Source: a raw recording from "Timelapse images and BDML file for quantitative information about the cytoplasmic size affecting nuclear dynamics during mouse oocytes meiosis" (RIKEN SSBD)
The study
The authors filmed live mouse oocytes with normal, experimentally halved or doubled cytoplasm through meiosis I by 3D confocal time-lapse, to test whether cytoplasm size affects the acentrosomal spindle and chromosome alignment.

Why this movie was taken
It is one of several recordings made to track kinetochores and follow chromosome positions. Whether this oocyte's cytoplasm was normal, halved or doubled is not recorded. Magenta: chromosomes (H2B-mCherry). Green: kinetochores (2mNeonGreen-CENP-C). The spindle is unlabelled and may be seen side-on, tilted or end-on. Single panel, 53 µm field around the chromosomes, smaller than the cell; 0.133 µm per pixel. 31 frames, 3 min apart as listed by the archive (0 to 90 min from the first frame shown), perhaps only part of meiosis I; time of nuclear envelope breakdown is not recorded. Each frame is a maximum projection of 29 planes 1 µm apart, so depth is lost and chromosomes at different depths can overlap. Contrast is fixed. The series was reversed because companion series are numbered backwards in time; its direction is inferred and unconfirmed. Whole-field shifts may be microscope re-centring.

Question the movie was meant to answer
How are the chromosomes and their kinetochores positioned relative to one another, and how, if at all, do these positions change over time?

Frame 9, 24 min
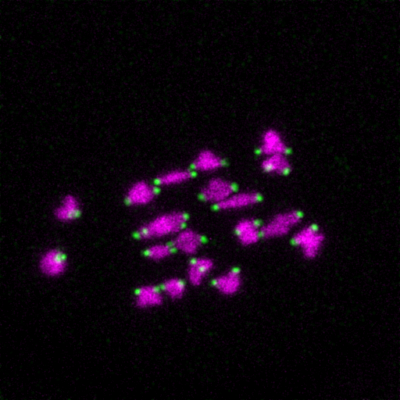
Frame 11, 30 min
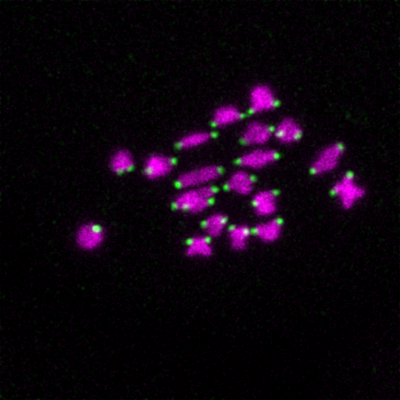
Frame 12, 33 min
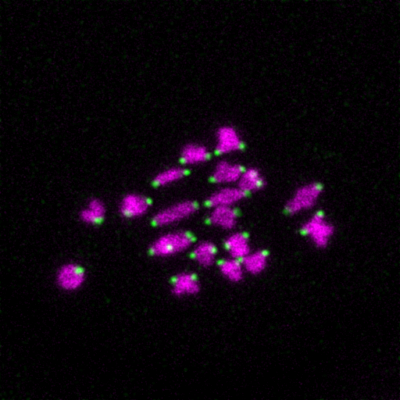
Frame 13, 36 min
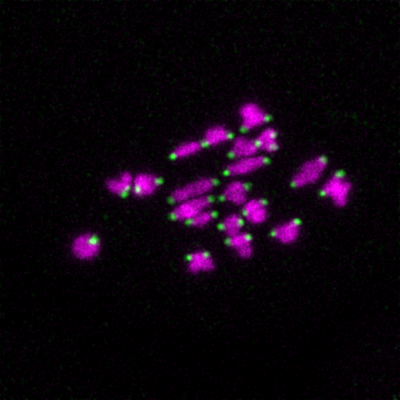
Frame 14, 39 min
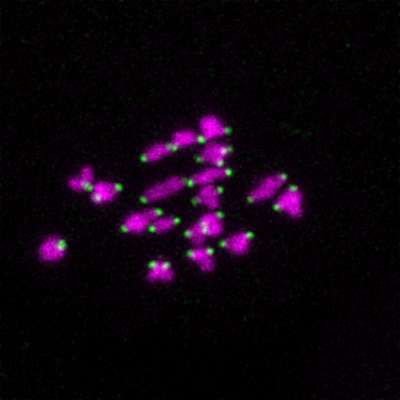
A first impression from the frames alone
A bivalent crosses the spindle with both kinetochores facing the end it is leaving. In most frames where its spots resolve between about 30 and 66 min, both CENP-C spots lie on the side facing its original end. The chromatin meanwhile leads toward and past the middle, and only from about 72 min do the spots lie at opposite ends, almost 4 µm apart. This is the geometry expected of a bivalent attached to its near pole and pushed away from it by forces on its arms, which then becomes bipolar after reaching the middle (inference). It would mean congression before biorientation, unlike the small stretched bivalent, which travels inward already bipolar. Identity is uncertain where it overlaps neighbours at 36–48 and 69–75 min.

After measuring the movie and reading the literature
Chromosome crosses oocyte array before its kinetochores separate
In one mouse egg cell, one paired chromosome crossed the chromosome group before its two attachment points were widely pulled apart; in most readable images those points sat on its trailing side, but only two steps show it actually moving that way, and the cause was not tested.

Stated first: the tests that would decide this, 3D tracking through two overlaps, pole or microtubule labels and motor perturbation, could not be run. The data are maximum projections of one oocyte, and the finding rests on one bivalent.

That bivalent does change ends. It begins in the right-hand group and finishes at the left edge, from about +14 to -8 µm relative to the array centre and from +3.9 to about -16 µm relative to a bipolar neighbour. The array also shrinks, but uniform shrinkage does not make one bivalent overtake another.

Both kinetochores are on the side being left in 6 of 9 resolvable frames between 30 and 66 min; the midpoint exceeds the later bipolar baseline in 7 of 9. At 30 min they clearly straddle the chromatin, at 54-57 min marginally. Trailing movement itself is directly seen in 2 of 3 consecutive one-sided steps, 60-66 min; 33-36 min went slightly the other way, and most of the inward run (39-48 min) is hidden. From 72 min the spots are 3.5-4.1 µm apart, like neighbours.

The backward posture is less special than it sounded. At 60-66 min the spots face the array centre, as in all 193 scored steps of isolated one-sided bivalents in four films, which moved neither leading nor trailing on average. Only 33 and 36 min clearly point away from the centre in that window. An outlier in L6 returns with kinetochores leading.

Could projection produce this? Crossing in the plane, no. Spot side, partly: whole-spindle tilt is unlikely because neighbours stay separated, but a tilt of this bivalent alone or a hidden swap is possible. Brightness argues against a swap with the first neighbour, not with the elongated bivalent overlapped at 69-72 min. Forward playback is supported only by slight, uneven signal loss; reversed, this is ordinary poleward pulling.

The safest reading is congression past the middle before stable biorientation, probably with earlier partial attempts. That order is established in mouse oocytes: chromosomes move along the spindle surface to a belt before homologs are stretched. Mitotic and fly work agrees, though the CENP-E route reviewed has a leading kinetochore. What may be left is this bivalent's overshoot with kinetochores often behind. Near-pole attachment and arm pushing are untested, and it kept moving outward after becoming bipolar.

It was not shown to repeat (0 of 3 other films, not tracked exhaustively). The probable source paper and the 2011 tracking study were not readable and may already show it.

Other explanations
Mechanisms within the best explanation (conditional, all untested):
1. Original-pole attachment plus arm pushing: about 20%. For: trailing at 60-66 min and backward-pointing spots at 33-36. Against: no trailing displacement at 33-36; straddling at 30; inward-facing posture at 60-66; no poles seen.
2. Lateral sliding by kinetochore motors, arms held outward: about 35%. For: inward-facing kinetochores. Against: the reviewed route has a leading kinetochore.
3. Carriage by a reorganising spindle: about 45%, alone or mixed. For: array compacts and rotates. Against: about 20 µm relative to M is more than uniform compaction gives.

Alternatives to the best explanation:
4. Identity swap: with M at 39-48 min about 4%; with the elongated bivalent at 69-72 min about 12%. The latter removes T's late biorientation, not the crossing to 66 min.
5. Reversed playback: about 8%. Then it is ordinary poleward pulling with kinetochores leading. Against: H2B 1.30 to 1.23 and spot signal 189 to 171 fall with displayed time, as in L6 and in L9, which ends anaphase-like; weak and focus-dependent, and H2B rises mid-movie to 1.35.
6. Projection or tilt of this bivalent alone: about 8%. Neighbours stay separated in plane (median 3.2-4.4 µm), which argues against whole-spindle tilt but not against one locally tilted bivalent.

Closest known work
NEAREST OPENED: PMC12457643 (passages): mouse oocytes; chromosomes congress along the spindle surface to the prometaphase belt (citing Kitajima et al. 2011), and spindle elongation then stretches homologs. Same: congression before homolog stretching. Left as possibly new: one bivalent's overshoot through the array with kinetochores on its trailing side in 6 of 9 frames.
Kitajima, Ohsugi & Ellenberg 2011, Cell 146:568: not opened; likeliest place for the same behaviour.
PMC5372006 (opened): mitosis review; congression without biorientation, arm ejection forces. Other cells.
PMC7475649 (opened): CENP-E review; mono-oriented chromosomes move with the leading kinetochore powering transport. Opposite polarity.
PMC4608789 (opened): Drosophila oocytes; lateral movement before end-on biorientation, possible CENP-E-driven return toward the other pole. Other organism.
PMC11423871 (opened, a check, passages): mouse oocyte chromosome repulsion perpendicular to the spindle; background.
PMC7253481 and PMC12214816 (opened): spindle bipolarization; nothing matching in the passages found.
PMC5716262 (tried): not in the open collection.

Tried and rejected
Drift or uniform compaction as the whole cause: rejected with M as landmark. T/M swap: disfavoured by integrated H2B. Whole-spindle tilt: disfavoured. General trailing rule: tested in 4 movies with rigid spot registration and not found; an array-centre version was noisier and gave small positive (leading) means, 0.15-0.89 µm per 6 min, clearest in L9. Both tests need isolated bivalents with exactly two spots, so they mostly sample peripheral outliers. E4 brightness discarded: early seeds hit wrong or merged objects. T not measured at 39-48 and 69 min.

